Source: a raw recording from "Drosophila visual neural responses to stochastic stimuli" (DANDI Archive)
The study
The authors image neurons of the motion-detection circuit in the optic lobe of living fruit flies during visual stimulation. They alter ion channel expression in single cell types to ask how the timing of excitatory and inhibitory inputs affects the speed tuning of the direction-selective cells T4 (light edges) and T5 (dark edges).

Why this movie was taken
It is one recording of many, from a female that is a genetic control going by its label (T4T5_GC6f_CacRNAi: cac RNAi transgene, no target cell type). T4 and T5 express GCaMP6f, which brightens as calcium rises; two-photon excitation at 930 nm. Left: fluorescence, fixed contrast. Right: dF/F against each pixel's 25th percentile in this clip, -41.8% (black) to +529.4% (white), dim pixels damped. The clip covers 0 to 59.69 s in 195 frames, each averaging 4 raw frames (about 0.31 s, using the stated 13 Hz; the series header says 3 Hz, taken as an error), so faster changes are blurred. It is only the first 780 of 12762 raw frames. Stimulus content and times are not stored; scale is not recorded. Stored frames appear already motion-corrected, so black margins or jumps may occur; bleaching is uncorrected. Horizontal stripes or uniform flicker are probably stray stimulus light. The view may be rotated or mirrored. No label identifies individual structures, or separates T4 from T5.

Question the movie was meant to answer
Does fluorescence in T4 and T5 change during the session in this control fly, and if so where, when and for how long?

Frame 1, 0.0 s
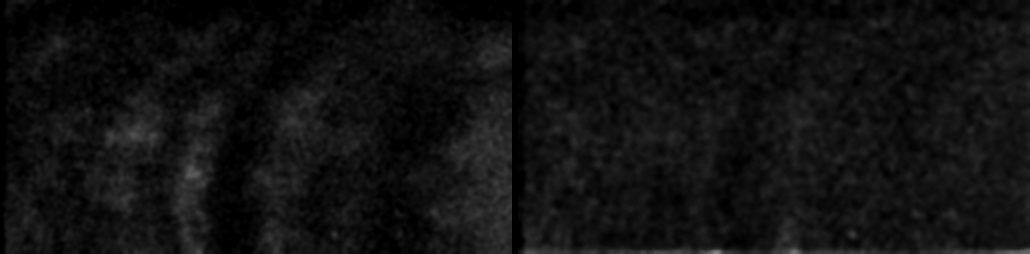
T4 and T5 are the first direction-selective neurons in the fly's ON and OFF motion pathways. From other work, T4 dendrites lie in the innermost medulla layer and T5 dendrites in the outermost lobula layer, and both send axons into four lobula plate layers, each tuned to one of four directions. Each dendrite compares excitatory and inhibitory inputs from neighbouring points in space that arrive with different timing, so motion one way depolarises the cell, opens voltage-gated calcium channels and brightens GCaMP6f. The study alters channels in single cell types to shift that timing; cac encodes such a calcium channel's pore-forming subunit. Here the RNAi has no target cell type, so the circuit should respond normally.

At this moment T4 and T5 appear near their resting calcium: GCaMP6f only faintly outlines two curved neuropil bands flanking a dark gap, a patch beside them and a diffuse area at one edge. The bands are probably layered dendrites or axon terminals, but I cannot assign them to T4, T5 or a particular neuropil. dF/F is almost flat, including in the close-up, with no response localised to a layer. The bright margin, and perhaps the small spot touching it, is more likely a motion-correction edge than calcium.

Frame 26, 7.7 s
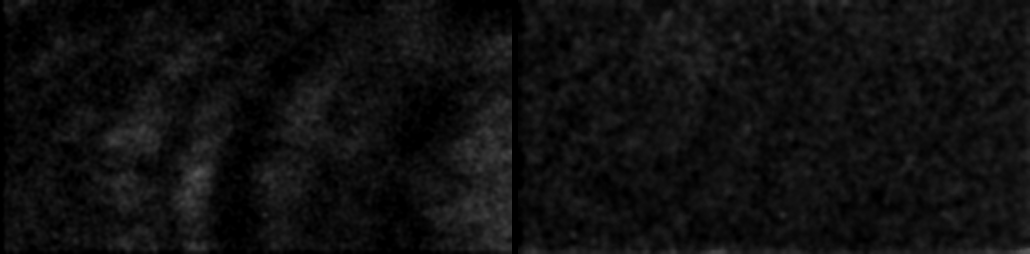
T4 and T5 stay close to resting calcium over these 7.7 s, with no lasting response in any layer. The two bands, the patch beside them and the diffuse edge area keep a similar faint glow, and dF/F ends nearly flat.

The departures are brief. At about 3.7 s a thin, straight process appears near the patch end of the field while the brighter band and the patch rise slightly, and by the next averaged frame all are close to baseline. The process shows again, more weakly, at about 5.8 to 6.2 s, this time with the layers quiet. A short calcium rise in some neurites could do this, since GCaMP6f decays within about a second. I think a small shift of the brain in depth is at least as likely, because a fibre sliding into the focal plane would appear suddenly along its length, and fainter lines also show there at 1.2 s. Its return along the same path makes it a real fibre, but such flickers cannot be tied to a stimulus.

The bright margin comes and goes independently of the neuropil, which supports reading it as a motion-correction edge.

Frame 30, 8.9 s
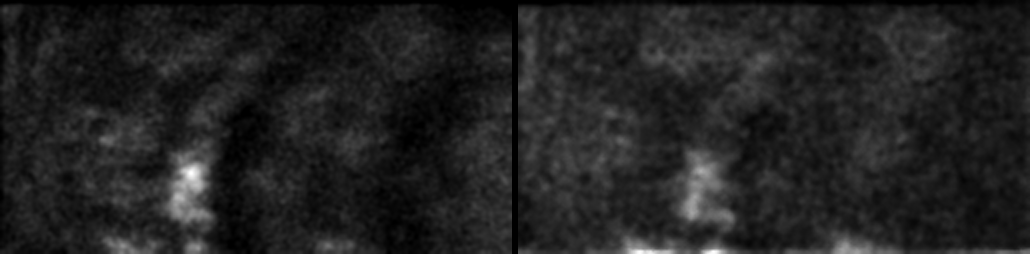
T4 and/or T5 neurites in one short stretch of the brighter band probably begin a local calcium rise, the strongest change so far. The patch beside the band brightens first, at 8.0 s, and fades. From 8.3 s dF/F climbs at the band's lower end and in a short sideways branch, then spreads up the band by 8.9 s, to well over 100% and still rising. A build-up over about 0.9 s, confined to one stretch, fits GCaMP6f following calcium entry into neighbouring columns, perhaps driven by an edge crossing their part of visual space.

The whole field also begins to brighten at about 8.0 s, by a similar amount in the dark gap and in the diffuse edge area, so this part is more likely stray stimulus light than calcium. If so, the screen is getting brighter as the neurites respond; no stimulus record can confirm this.

Tissue movement contributes too: the dark gap bends and the margin shifts. A neurite sliding into focus could explain the branch and some of the rise.

The spots at the margin brighten with the band and extend inward, so I now think they include neuropil, not only a motion-correction edge.

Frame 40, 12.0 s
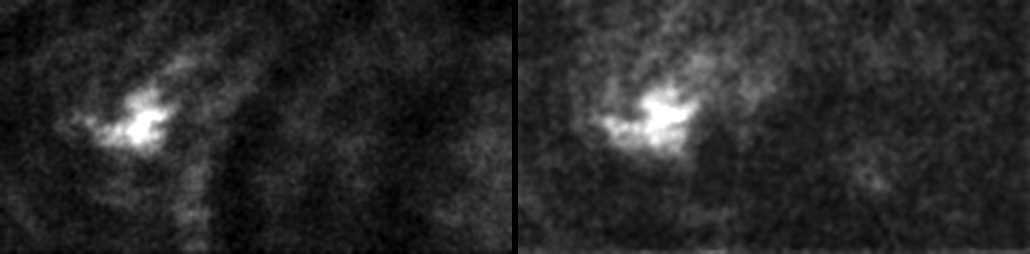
T4 and/or T5 neurites now respond one place after another. The first group, in the lower stretch of the band, holds its calcium high until about 10.2 s, then falls close to rest by 11.1 s, roughly as GCaMP6f would after calcium entry stops. Because the band itself stays visible in place while its signal fades, I now favour calcium over refocusing for that event. Across the gap, the far half of a strip just beyond the opposite band also rises from 9.2 to 9.8 s, and its far end rises again, more strongly, at 11.1 s.

A second, stronger response starts at the far end of the layer just outside the first band at 11.1 s, grows at 11.4 s, and by 12.0 s occupies the middle of that layer with a sideways branch, near the top of the dF/F scale. The first band and the strip across the gap carry much weaker fronts in the same direction at nearly the same time. Columns in these neuropils map visual space, so a moving edge could produce this sequence, with the strongest layer preferring its direction. The field-wide background is still rising, so it may be a light edge acting on T4. These are guesses without stimulus or layer labels.

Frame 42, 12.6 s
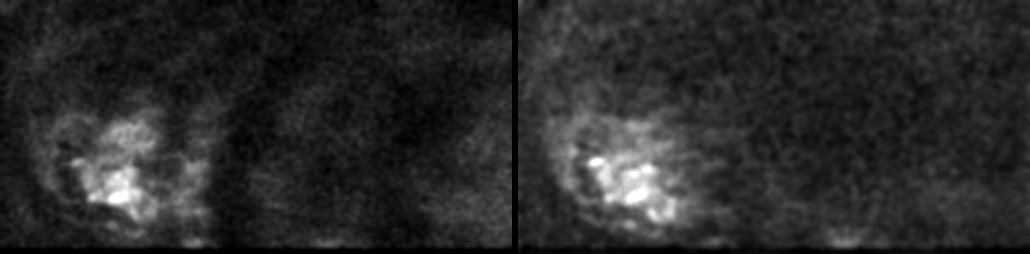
The active T4 and/or T5 group keeps moving along the outer layer: neurites in its middle pass their peak while those toward the lower end take over. At 12.3 s the middle is still near the top of the dF/F scale as the stretch below begins to rise; by 12.6 s the middle has dimmed markedly and the lower stretch is strongest, broken into bright clumps and thin arcs around dark spaces. The clumps may be dendritic or terminal clusters, though single cells cannot be separated.

Since 11.1 s this response has advanced in one direction, from the far end to the lower end, which strengthens the idea of an edge crossing a retinotopic map. Falling calcium behind the front and new entry ahead would explain it. The inner band gains only slightly, so the response remains largely layer-specific.

The dark margin widens, so the tissue also shifted; refocusing may sharpen the arcs and contribute to the drop in the middle, and the glow at the margin is ambiguous.

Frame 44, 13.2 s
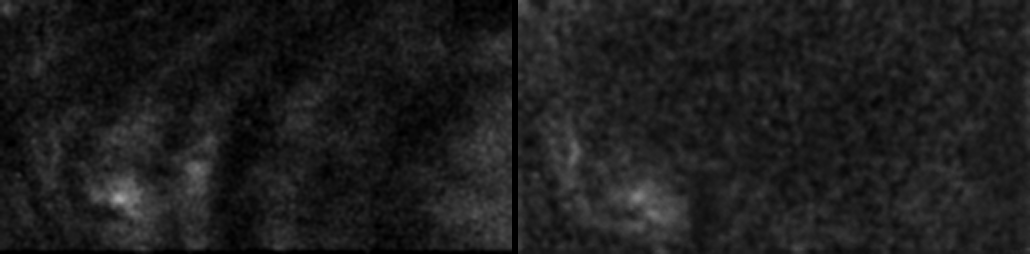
The T4 and/or T5 group in the outer layer shuts down: calcium entry has probably stopped, and GCaMP6f follows the falling calcium back toward rest. The clumps that were brightest at 12.6 s lose about half their dF/F in the first averaged frame and more than half of the remainder in the next. At 12.9 s the middle is already near rest while the lower end is at its strongest, with a thin strip along the layer's outer side, so the front does reach that end. By 13.2 s only a weak glow remains at both places. The edge may have left the part of visual space imaged here.

A halving within about 0.3 s is plausible for GCaMP6f, but the sharp arcs vanish as the dark margin narrows, so tissue moving out of focus probably exaggerates it. The inner band stays visible with almost no dF/F, which argues against focus loss alone. The glow at the margin disappears as the margin narrows, so I now give it less weight as neuropil.

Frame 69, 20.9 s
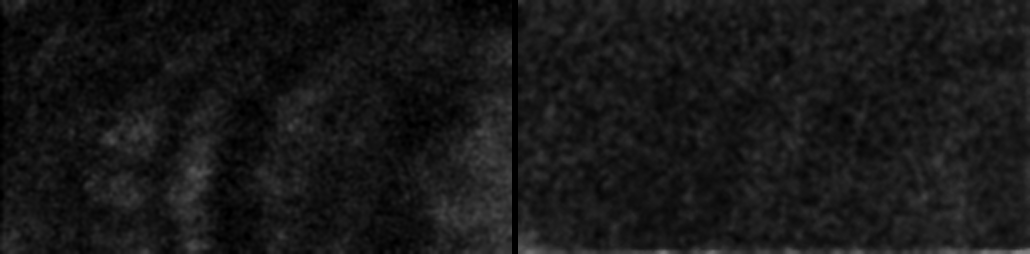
T4 and T5 are back at resting calcium and stay there. The last glow at the lower end of the outer layer is gone by 14.5 s, so GCaMP6f finishes decaying within about 1.3 s, and dF/F then shows no local signal to 20.9 s. It does sit about 20% higher across the whole field than before 8 s, by nearly the same amount in the dark gap and in bright neuropil, so this is more likely stray light from a brighter screen than raised calcium. If so, T4 and T5 ignore steady light and respond only while something moves, as expected of motion detectors.

The two bands, the patches beside the brighter one and the diffuse edge area keep their faint resting glow in place. The responding tissue therefore still seems to be in the focal plane, which supports a real fall in calcium at the end of the response.

Two small departures do not last. The lower inner band brightens slightly at 15.7 s, barely above noise in dF/F. At 19.7 s its cut end shows a small striped glow at the margin, more likely motion correction or stray light than calcium entry.

Activity so far is thus one bout, about 8 to 13 s, between quiet periods.

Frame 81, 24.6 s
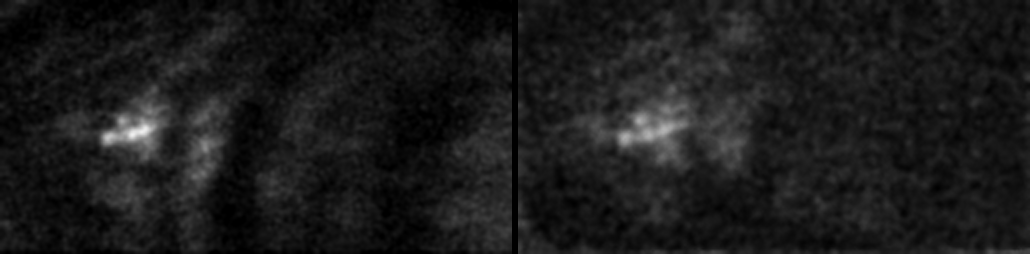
T4 and/or T5 neurites begin a second bout, again travelling along the outer layer from its far end toward the lower end. Apart from a faint glow in the outer layer's lower patch at 22.5 s, calcium stays at rest until about 22.8 s. At 23.1 s a thin, straight process lights up, joined at 23.4 s by a diffuse patch beyond the opposite band's far end. A bright spot marks the far end of the outer layer at 23.7 s; by 24.0 s its far stretch is active, and by 24.6 s that has largely faded while the middle shows a bright, branched clump with dF/F well over 100%.

This order and pace resemble the wave at 11.1 to 12.0 s, about 12 s earlier, so the same columns are probably being recruited again by a similar edge. The field-wide background has been falling since about 20 s, so the edge may now be a dark one acting on T5; no stimulus record confirms it.

The inner band carries a weaker front in step with the outer one, as it did in the first wave. It is about as strong as then, but the outer layer is weaker, so the response is less confined to one layer.

The bands keep their places as the process appears just before the wave, so calcium in that fibre is plausible here.

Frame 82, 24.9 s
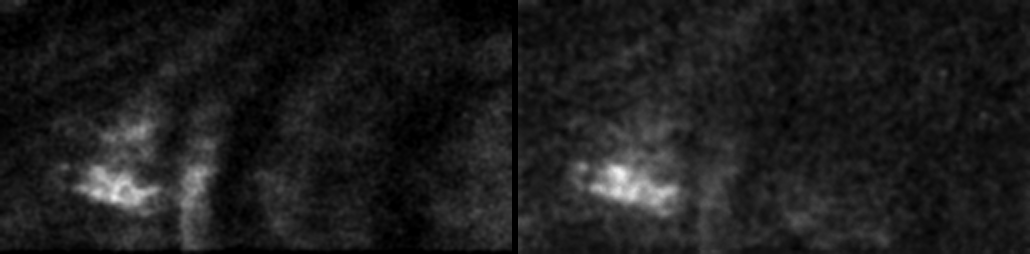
The second bout moves on to the next T4 and/or T5 neurites along the outer layer, as calcium entry probably starts in the lower stretch while it stops in the middle. Within about 0.3 s the middle clump loses most of its dF/F, and a stronger, lumpy cluster appears below it, at several hundred percent. The middle neurites remain faintly visible in place, so their dimming is more likely falling calcium than loss of focus.

The active neurites form a strip across the layer, short along the direction of travel. An edge exciting a few neighbouring columns at a time could produce this, and the order repeats the first bout, though no stimulus record confirms it. The lumps are probably clustered dendrites or terminals; single cells cannot be separated.

The inner band's weaker signal also shifts toward its lower end, so both layers seem to follow the same map position. The opposite band's lower end is barely above noise.

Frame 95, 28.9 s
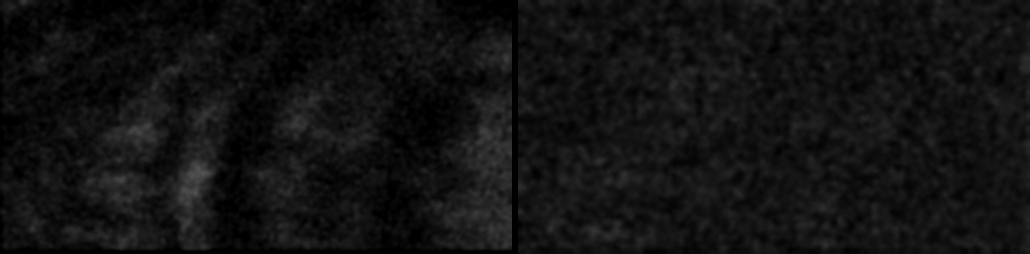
The second bout ends as calcium entry into the T4 and/or T5 neurites probably stops and GCaMP6f follows the falling calcium. By 25.5 s the lumpy cluster has lost just over half its dF/F, while a weaker, diffuse signal is strongest at the lower end of the outer layer, so the advance continues to that end as in the first bout. The inner band peaks at 25.2 s, slightly after the outer layer. The tissue near the lower ends of the opposite band and the strip beyond it also brightens, though this lies beside the ambiguous margin.

At 26.2 s only weak, scattered signal remains, including a faint rise in the middle of the opposite band and then of the strip beyond it. It is nearly gone by 27.1 s, and dF/F is flat by 28.9 s with the resting bands still in place, which argues against focus loss. The field-wide background falls back to its early level over the same seconds, as if the screen had finished darkening.

The thin process stays faintly visible to 27.7 s while the layers quieten, so its brightening need not accompany their response; it could be refocusing, or calcium in a fibre with its own timing.

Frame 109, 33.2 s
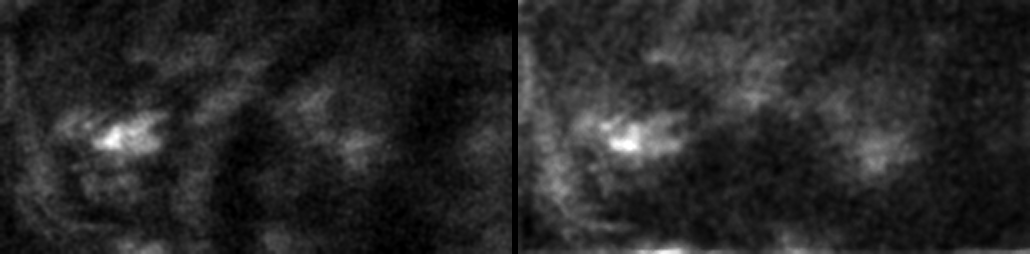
T4 and/or T5 neurites begin a third bout after resting quietly to 31.7 s, and it engages more of the tissue than the first two. From 32.0 s a lumpy cluster in the middle of the outer layer brightens, and by 32.6 s it is strong, with weaker, diffuse signal toward the far end. By 33.2 s the cluster is stronger and has crept only slightly toward the lower end, so I see no fast wave yet. A patch beyond the opposite band also climbs clearly in dF/F, so calcium is probably entering neurites on both sides of the dark gap together. A stimulus covering more of visual space, or moving in another direction, could do this; that is a guess.

The whole field, including the dark gap, brightens from about 32.6 s as it did at 8 s, which is probably stray stimulus light and accounts for much of the diffuse rise.

Tissue movement is substantial too. The inner band's lower stretch does not share the field-wide gain, while curved fibres appear outside the outer layer, so refocusing may explain those fibres. The cluster sits where a resting patch was already visible, so I trust it most as calcium.

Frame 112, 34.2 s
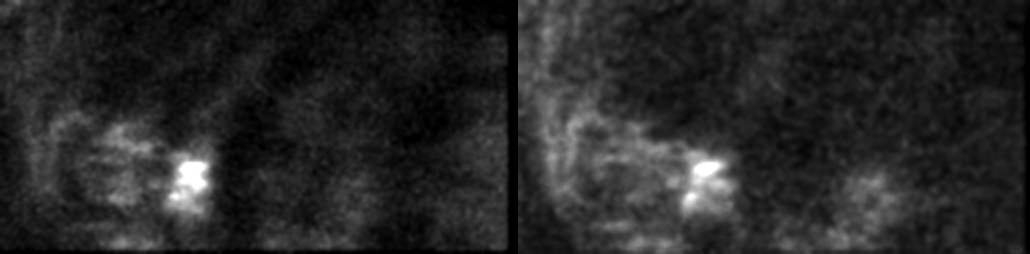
T4 and/or T5 activity in this third bout switches layers: neurites in the lower stretch of the inner band fire strongly just as the outer-layer cluster shuts down. The outer cluster stays active to 33.8 s, reshaping into branched arcs while weaker signal spreads to the clumps below it, so activity drifts slowly toward the lower end. By 34.2 s its dF/F has mostly collapsed, and two bright clumps dominate the inner band, near the top of the scale.

Across the gap, the patch beyond the opposite band does not fade but slides the same way over the same second, reaching the strip's lower end by 34.2 s. Two separate layers drifting together suggests one stimulus moving slowly across a shared map.

The inner band was visible there but almost silent in dF/F at 33.5 s, and the jump comes within one averaged frame, so rapid calcium entry fits better than refocusing, although the tissue still shifts. This is roughly where the first bout began, but there the inner band led the outer layer. A stimulus changing direction between layers tuned differently could reverse the order; that is a guess.

A spot by the margin at the opposite band's lower end brightens at 33.5 to 33.8 s and fades.

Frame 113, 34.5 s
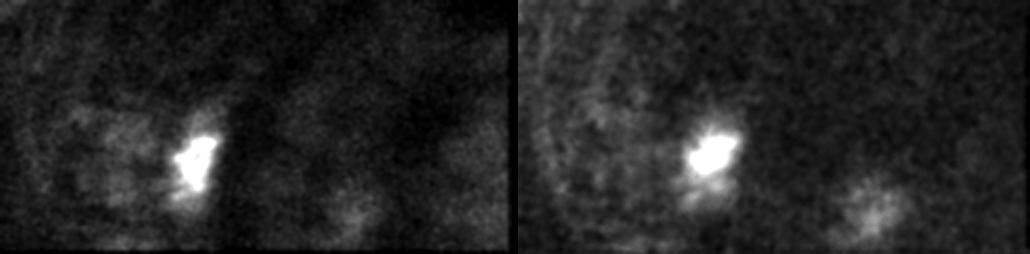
T4 and/or T5 neurites in the inner band continue their strong response, and the active site now moves up the band, away from the lower end. The upper clump grows and merges into one large focus at the top of the dF/F scale, so its true peak is hidden, while the lower clump drops from near that level to a weak glow. Calcium entry has probably stopped in the lower neurites and is recruiting those above. This is opposite to the outer layer's advance in the first two bouts, but matches the inner band's upward spread at 8.3 to 8.9 s. Two layers preferring opposite directions would behave this way, though without stimulus records that is a guess.

The outer layer fades further, along with the curved fibres outside it, so refocusing may add to that loss. Across the gap, the patch beside the opposite band becomes more compact, with its centre slightly nearer the lower end. Because the two sites shift in opposite senses, a simple sideways tissue movement cannot explain both.

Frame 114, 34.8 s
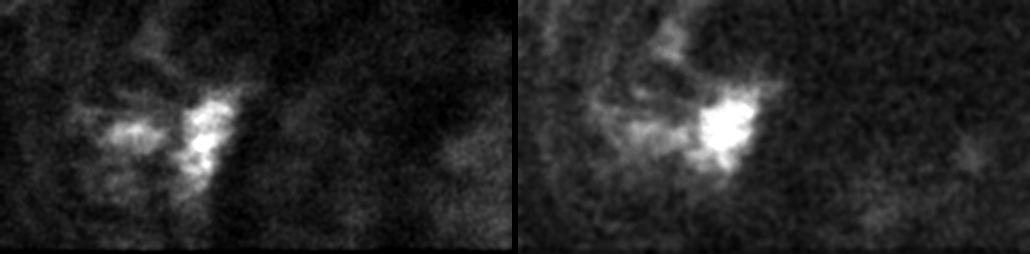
T4 and/or T5 neurites farther up the inner band join the response as those below let go, so the active site keeps moving away from the lower end. The dF/F focus is at its largest here, with more of the band at the top of the scale than a frame earlier. In raw fluorescence it is longer, clumpier and less saturated, but this stretch of the band rests dimmer, so that does not show calcium entry weakening; relative to rest, the response is at or near its peak. The resting patch in the outer layer stays in place while the focus moves, which argues against a simple sideways shift of the tissue.

That outer patch brightens again beside the focus, clearly in dF/F though well below the inner band, and a weak patch appears toward the layer's far end. Both layers may be following the same map position, as in the second bout, but the tissue still moves slightly and refocusing could add to these weaker gains.

Across the gap, the patch beyond the opposite band has nearly faded, while a small spot farther along that side is barely above noise.

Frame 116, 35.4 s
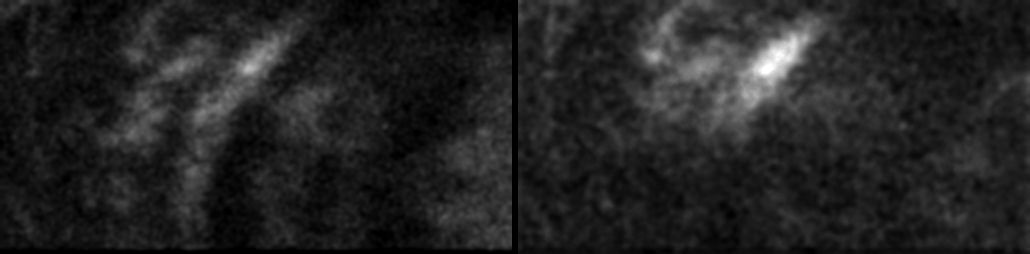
T4 and/or T5 neurites near the far end of the inner band now carry the response, while those behind them return toward resting calcium. The active site has moved steadily since 34.2 s, away from the lower end. It stretches up the band at 35.1 s, and by 35.4 s it is a narrower strip along the upper stretch, with mean dF/F down by about 40% from its peak and an even weaker raw signal because this stretch rests dimmer. The lower band stays visible with little dF/F, so calcium has probably fallen there as the front passed. Fewer active columns, or an edge nearing the limit of the imaged visual space, could explain the weakening.

The outer layer carries a front about half as strong at the same map position, moving the same way, opposite to its strong advances in the first two bouts. This fits layers that share one map but prefer different directions, though that remains a guess without stimulus records.

The opposite band's resting glow reappears, and dF/F begins to rise weakly in its middle. A bent process sharpens then fades, so slight refocusing probably contributes to the smaller changes.

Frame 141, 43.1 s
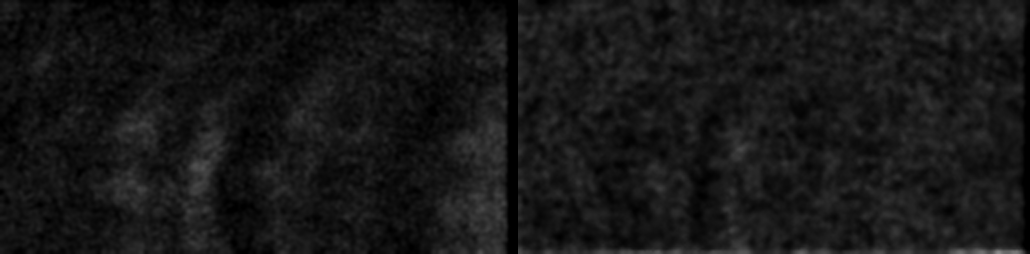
The third bout ends, and T4 and T5 return to resting calcium and stay there. At 35.7 s the inner and outer fronts reach the far ends of their layers, and at 36.0 s the opposite band's far half rises weakly too, so neurites on both sides of the gap follow the same sweep. By 36.6 s all local dF/F is gone. Calcium entry has probably stopped, and GCaMP6f has decayed within about 1 s, much as after the first bout. The lower inner band and the outer patches keep their resting glow in place, which argues against wholesale focus loss. The background stays raised across the field, again more like stray light than calcium.

From about 40.6 s, a faint brighter strip flanks a darker one along the lower inner band. This paired pattern suggests a slight sideways shift of the band rather than calcium entry. The margin glow at the end looks like the earlier motion-correction edge.

The three sweeps crossed the middle of the layers at about 12, 24 and 35 s. Intervals of roughly 11 to 12 s, with the direction reversed on the third, fit a timed stimulus series better than spontaneous activity, though that is a guess without stimulus records.

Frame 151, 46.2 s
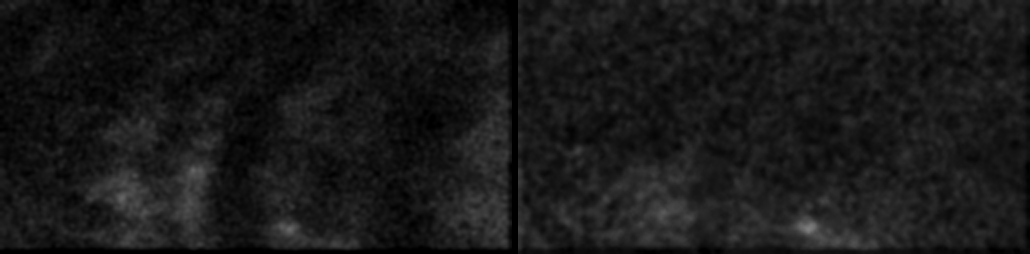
T4 and/or T5 neurites probably begin a fourth bout at the lower ends of the layers, after resting for about 9 s since the third. Until 45.5 s calcium stays at baseline, apart from a faint glow in the outer layer's lower patch near 44 s. At 45.8 s a compact spot appears across the gap, near the opposite band's lower end beside the margin. By 46.2 s a weak, diffuse dF/F rise covers the outer layer's lower patch and the tissue between it and the inner band while the spot persists. Calcium may be starting to enter several neighbouring columns, but so weak a rise cannot show whether this will build or travel. The start differs from the first two outer-layer waves, which began at the far end; an edge moving another way could do this, though that is a guess.

Tissue movement is a real alternative: the margin changes in the last frame, and the inner band dims above while staying bright below. The spot resembles the one at 33.5 to 33.8 s, also early in a bout, but its place beside the margin keeps it ambiguous.

The brighter strip along the inner band has faded, and its darker partner lingered to about 45 s without a response, consistent with a sideways shift.

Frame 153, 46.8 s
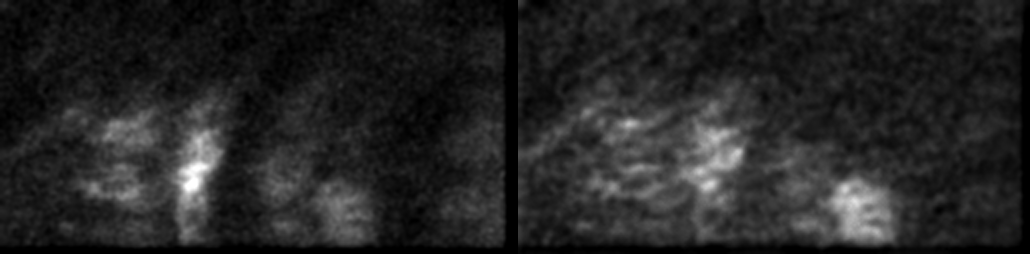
T4 and/or T5 neurites now engage in a full fourth bout, so the weak rise at 46.2 s did build, but the inner band rather than the outer layer dominates on this side of the gap. Its lower half jumps to a strong response by 46.5 s. By 46.8 s the lower end has weakened and clumps farther up have joined, so calcium entry is probably advancing away from the lower end, as in this band's first and third bouts. That repetition fits a consistent direction preference, though no stimulus record can test it.

The outer layer lights more weakly, as thin arcs and branches over its lower half, and its front moves up in step with the inner band's. Across the gap, a compact patch beyond the opposite band grows to several hundred percent dF/F, the opposite band's own lower stretch rises more weakly, and the earlier marginal spot fades. Neurites in all the visible layers are therefore active at the same map position, as an edge crossing a shared map would make them.

The margin widens and a thin outer process appears, so refocusing may contribute to the arcs. The diffuse edge area hardly changes, which argues against a large loss of focus.

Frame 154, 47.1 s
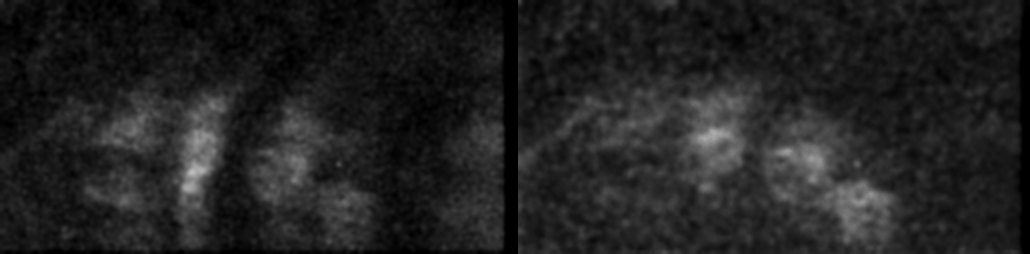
T4 and/or T5 neurites in the opposite band now join the fourth bout fully, while calcium entry near the lower end is probably already stopping. At 46.8 s this band had responded moderately in its lower stretch; now the signal is stronger and reaches farther up, to over 200% dF/F at its brightest. The compact patch beyond it weakens but stays active. In the inner band the signal drops most in the lower part, leaving a focus higher up, so its front still advances the same way. The two bands move in step, so neighbouring columns recruited in turn by one edge could explain both, though that is a guess.

The outer layer's thin arcs mostly fade from dF/F, leaving a weak front farther up, while its resting patches stay visible. The dark margin along the lower edge closes in this frame, so refocusing probably exaggerates the loss of the arcs. The diffuse edge area stays as bright as before, and a return to the usual plane should bring the opposite band to baseline rather than well above it, so calcium is the better explanation there.

